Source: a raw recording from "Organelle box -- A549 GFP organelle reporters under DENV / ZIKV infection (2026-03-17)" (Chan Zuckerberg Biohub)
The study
Live human A549 lung adenocarcinoma cells, each well carrying one GFP-tagged organelle marker, were imaged in 3D every 6 h on a spinning-disk confocal, in two uninfected wells, one dengue-infected well and one Zika-infected well.

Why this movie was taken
It is one of nine NPM1 fields from the dengue well (C1), in a collection made to follow organelles during infection; it was not chosen for what it shows. Left: GFP-tagged NPM1, a nucleolus marker, as a maximum projection that may not span the whole cell depth, shown with gamma 0.7; the brightest parts can saturate. Right: label-free phase, one plane, reconstructed from brightfield. Five frames, at 0, 6, 12, 18 and 24 h after the first; filming began a few hours after virus was added, exact delay and dose not given. 0.353 µm per pixel. No channel reports which cells are infected. Cells can move, divide or detach unseen between frames. Bleaching, drift and focus are uncorrected. Fields of one well may overlap and are not independent replicates.

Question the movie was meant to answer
Over 24 h in a dengue-exposed well, do the NPM1 signal and the cells' number, shape and appearance change or stay the same, and how does this compare with uninfected and Zika wells?

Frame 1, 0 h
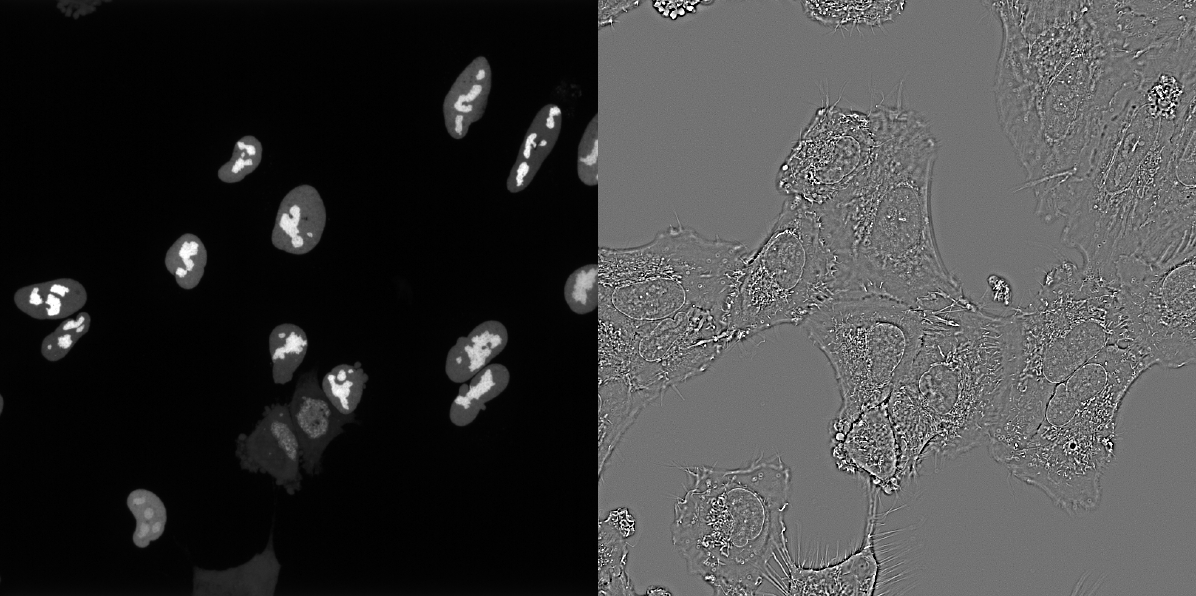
These A549 lung carcinoma cells carry GFP-tagged NPM1, a protein concentrated in the nucleolus's granular component, where ribosomal subunits are assembled. NPM1 exchanges continually with the nucleoplasm, so its distribution reflects nucleolar organisation: it typically leaks out when rRNA synthesis is blocked and disperses when nucleoli disassemble in mitosis. Dengue replicates on ER membranes in the cytoplasm, but its capsid protein, and NS5 in some serotypes, are known to enter the nucleus, and capsid can reach nucleoli. The experiment asks whether nucleoli or cell survival change over a day of exposure; no signal here identifies infected cells.

Most cells now look like interphase cells with assembled nucleoli: NPM1 fills a few large, lobed bodies over a dimmer nucleoplasm, and the cells are spread in loose patches with intact outlines. One kidney-shaped nucleus differs, with rounder, weaker nucleoli and more nucleoplasmic NPM1, possibly from nucleolar stress or just a different cell state. Two adjoining cells have NPM1 throughout the cytoplasm and around a mottled central region, one of them bar-like. They are probably sisters leaving mitosis, with NPM1 still on the chromosomes; blebbed edges fit that, and similar pairs occur in uninfected wells, so injury is less likely. A third cell, cut by the field edge, is spread but holds even NPM1 with no nucleus or nucleolus in view: mitosis without rounding or damage are both possible. A few shrunken, granular bodies are probably dead cells or debris, present already and not attributable to virus.

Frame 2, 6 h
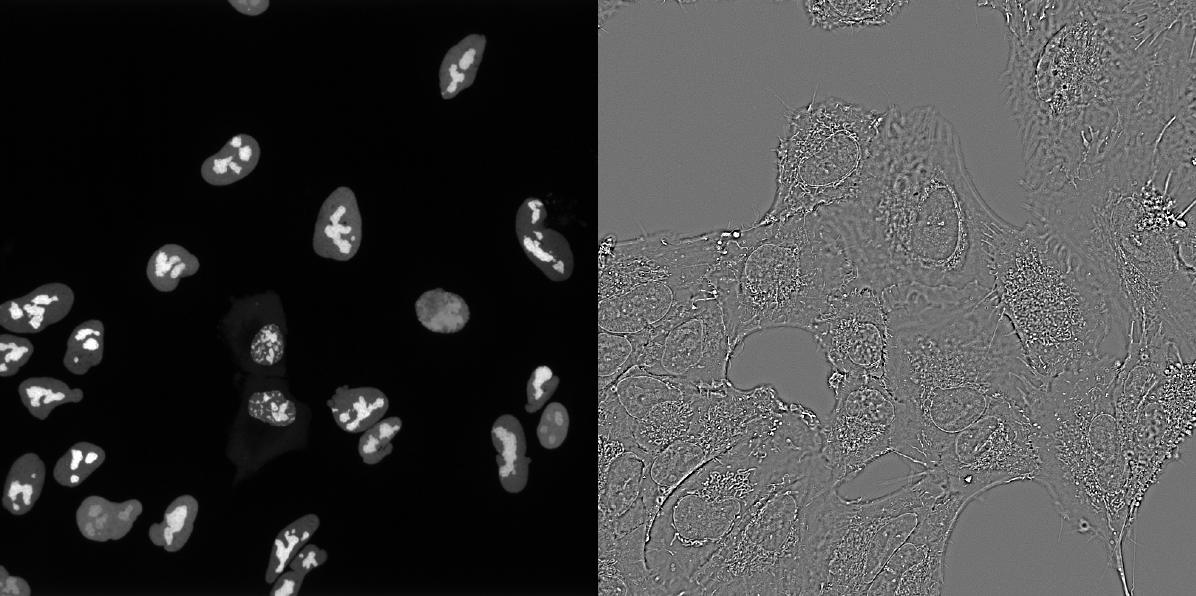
The population is still dividing and moving, with no sign of general nucleolar breakdown. Labelled nuclei rise from about 16 to about 26, and cells have spread over much of the formerly open space, from about 60% to 75% of the field, leaving a few gaps. Division alone is unlikely to add that many in 6 h, so migration into the field probably contributes.

Two neighbouring cells hold NPM1 in many small bodies as well as larger ones, with faint NPM1 left in the cytoplasm. They are probably sisters in early G1, whose prenucleolar bodies are fusing into nucleoli as rRNA synthesis resumes. The pair at 0 h may likewise have been sisters leaving mitosis, but whether these are the same cells is unclear.

Another rounded nucleus has lost sharp nucleoli and shows mottled NPM1 confined within it, in a spread cell full of coarse granules. This is probably prophase disassembly, though nucleolar stress could look similar. A few nuclei have rounder, weaker nucleoli, as one did at 0 h. Most keep compact, lobed nucleoli, so any dengue effect is not yet evident.

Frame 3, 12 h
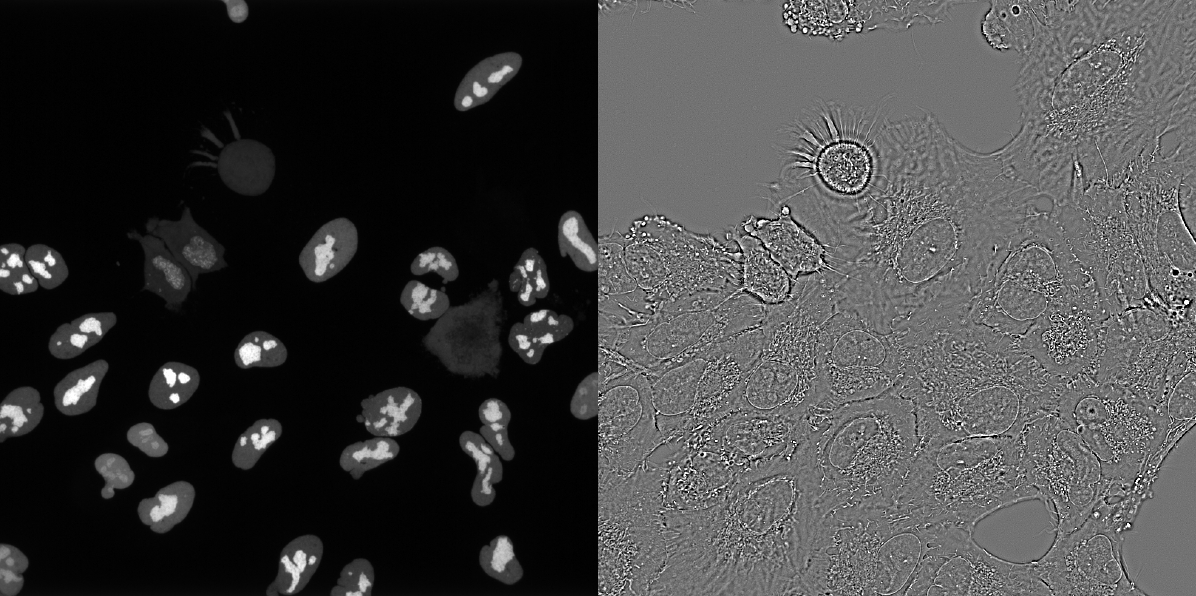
The population is still cycling, and nucleoli are disassembling and reforming with it. One cell at the open margin has rounded up on retraction fibres with NPM1 spread evenly through it, as expected in mitosis. Two compact, adjoining cells nearby have cytoplasmic NPM1 and finely mottled nuclei, probably sisters just out of division whose nucleoli have barely begun to assemble. They resemble the 0 h pair, making mitotic exit more likely than injury there.

Where a large, lobed nucleus with weak nucleoli lay at 6 h, two smaller ones now share that weak contrast and, together, about its area. They are probably its daughters, which would favour an inherited nucleolar state over acute stress; their nucleoplasm is brighter than most neighbours', so low expression alone is a poor explanation.

Around the place of the mottled nucleus of 6 h there are now two adjoining nuclei with formed nucleoli, possibly sisters, and a flatter, coarsely granular cell with diffuse NPM1 and no distinct nucleus. All lie within about 15 µm of it. Either the pair are its daughters, or it became the flat cell, whose granules resemble its own; 6 h steps cannot decide. Mitosis without full rounding or damage could explain the flat cell. Elsewhere nucleoli remain compact, labelled cells number about 32, and spreading cells have closed several gaps. No widespread nucleolar or cytopathic dengue effect is evident.

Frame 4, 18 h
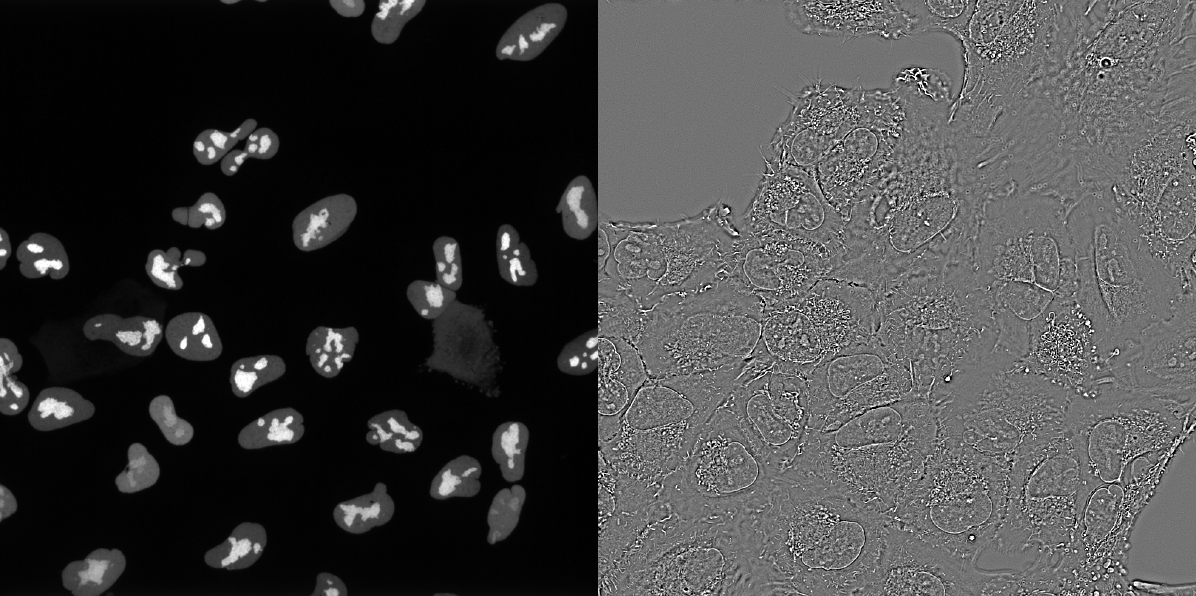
The dividing cells have gone back into interphase, and their nucleoli have reassembled. Where the rounded cell stood at the margin, two lobed nuclei now lie together with compact NPM1 bodies, probably its daughters. The mottled pair beside it has probably become the two nearby nuclei with bright nucleoli and no cytoplasmic NPM1. If so, NPM1 re-import and prenucleolar-body fusion finished within 6 h, suggesting that ribosome production restarted. Their deep lobes could reflect uneven nuclear reassembly or crowding.

The flat cell still has diffuse NPM1, no distinct nucleus and coarse granularity. Mitosis usually lasts about an hour, so ordinary mitosis, suggested at 12 h, now looks unlikely; injury, slow death or prolonged arrest fits better, cause unknown.

Another large, spread cell now has faint NPM1 in its cytoplasm although its nucleoli are fully formed. The nucleus that was probably its own at 12 h had a clear cytoplasm and was already large, so a leak from the nucleus is likelier than slow re-import after division, though the tracking is uncertain.

The presumed sisters with weak nucleoli persist, supporting a stable cell state. Elsewhere nucleoli remain compact, and labelled cells number about 33, so the rise has slowed. No field-wide dengue effect is evident.

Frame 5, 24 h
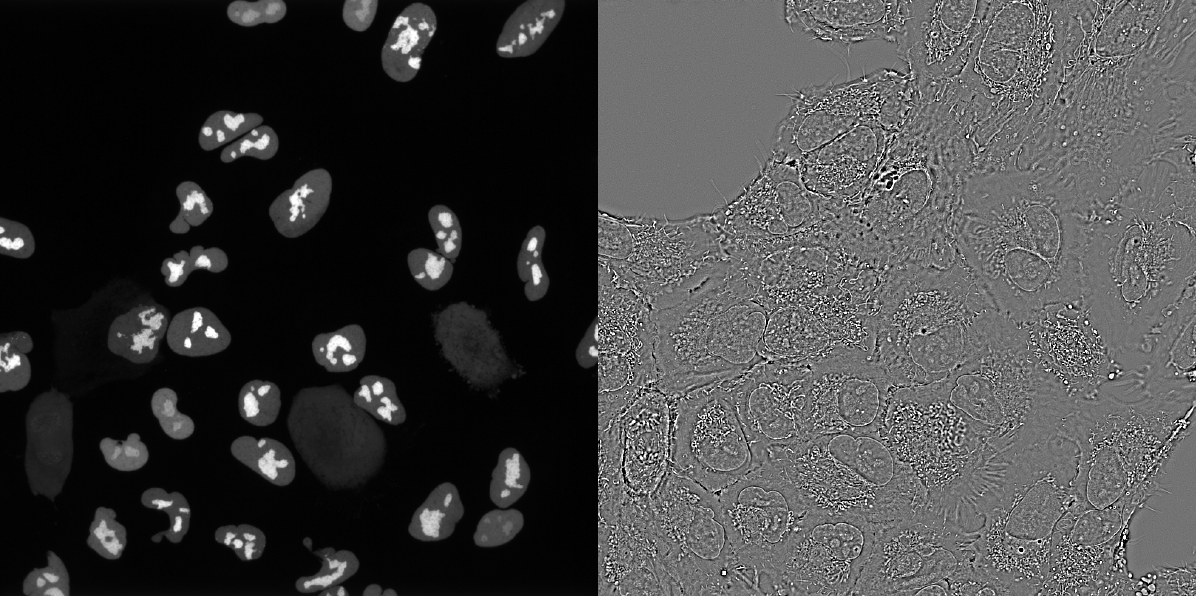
Most cells keep assembled nucleoli, but two more have newly lost them. The elongated cell is finishing mitosis: two faintly NPM1-coated masses lie about 13 µm apart along its axis within NPM1-filled cytoplasm, as expected of chromosome sets in late anaphase or telophase; NPM1 belongs to the layer that coats mitotic chromosomes (PMC4032110). It lies where an interphase nucleus stood at 18 h and has stayed attached and elongated, so cells here can divide without a rounded stage being caught. The broad, smooth-edged cell, coarsely granular within, holds NPM1 throughout with no distinct nucleus or separated masses. Earlier mitosis would do this, but the granular flat cell looked similar at 12 h and never recovered, so arrest or injury is possible. That flat cell still has diffuse NPM1 and a ragged edge but remains attached, weighing against rapid lysis.

The spread cell with formed nucleoli still has faint cytoplasmic NPM1, so that leak is lasting. The presumed daughters at the open margin have become smoother, adjoining nuclei, so their deep lobes were probably partly transient. The weak-nucleoli pair persists. Labelled cells have barely increased, to about 35, and the layer remains attached.

Overall, these 24 h show growth followed by a plateau, without general nucleolar breakdown or cytopathic effect. With infection unmarked, subtle or delayed dengue effects remain possible, and attributing the few abnormal cells needs the uninfected and Zika wells.

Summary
NPM1 concentrates in the nucleolus, where ribosomal subunits are assembled, and disperses when nucleoli disassemble, so it reports both nucleolar organisation and mitosis. Throughout, most A549 cells kept compact, lobed nucleoli. Labelled cells rose from about 16 at 0 h to 26 at 6 h, 32 at 12 h and 33–35 at 18–24 h, through division and probably migration, and the cells closed most gaps. Nucleoli came apart and reformed with the cell cycle: probable sisters were leaving mitosis at 0, 6 and 12 h, a rounded mitotic cell at 12 h was replaced by two nuclei with nucleoli at 18 h, and an elongated cell at 24 h held two separating, NPM1-coated chromosome masses.

One cell departed from this cycle. A flat cell with diffuse NPM1 and no visible nucleus appeared at 12 h and stayed so to 24 h. It may be the mottled, probable prophase cell of 6 h, having dispersed its nucleoli without dividing, but two adjoining nuclei that appeared equally close at 12 h could instead be that cell's daughters. A second, broad diffuse cell appeared at 24 h, and the 0 h frame cuts through one at the field edge, so this state is not exclusively late.

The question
The movie answers partly. Within this field, cell number about doubled, mostly by 12 h (0–12 h frames), and then levelled off. Most nucleoli stayed compact (all frames), while the cells became more crowded, with no widespread rounding, lysis or detachment. A few cells changed: one held diffuse NPM1 from 12 to 24 h, another did at 24 h, and one leaked faint NPM1 into its cytoplasm from 18 h. NPM1 amount cannot be judged reliably from saturated, gamma-adjusted projections. Compared with three uninfected fields from the same experiment, compact nucleoli, sisters leaving mitosis and occasional weak-nucleoli nuclei look alike, and a similar share of nuclei is indented at 24 h; nuclear number in those fields rose about two- to threefold from sparser starts. No clear flat, nucleus-less cell appeared in them, whereas a second dengue field and a Zika field had some, but such cells are too rare here to attribute to virus. The Zika field also showed more strongly indented, ring-like or fragmented nuclei by 18–24 h, not seen to that extent here. With infected cells unmarked, lack of a general change could mean resistant nucleoli, few infected cells or too little time.

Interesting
1. The flat granular cell kept diffuse NPM1 for at least 12 h, perhaps from mitotic arrest without rounding or from nuclear-envelope damage. Persistence is fairly certain, origin and cause unknown. Imaging every 5–10 min with DNA and lamin markers, then staining for phospho-histone H3 and dengue antigen, would separate these.

2. Weak, rounded nucleoli probably passed from one nucleus (0–6 h) to two daughters (12–24 h). Their nucleoplasm is brighter than in most cells while the nucleoli are dimmer, which suggests a stable shift of NPM1 out of nucleoli rather than low NPM1-GFP expression. Moderately sure, as tracking is inferred; similar nuclei in uninfected wells make a dengue-specific cause unlikely. Frequent imaging, endogenous NPM1 staining and nascent-rRNA labelling would test it.

3. One spread cell with formed nucleoli showed faint cytoplasmic NPM1 at 18 and 24 h, although its probable nucleus had a clear cytoplasm at 12 h. A leaky nucleus or an overlapping neighbour could explain this, slow re-import after division less easily; low confidence. Dengue infection is reported to deplete nucleoporins by 24 h in liver-derived cells (PMC7354628), but cells of this kind also occur in an uninfected field, so infection is not required. A nuclear-import reporter, a membrane marker and full z-stacks would distinguish the causes, with dengue staining to test association.

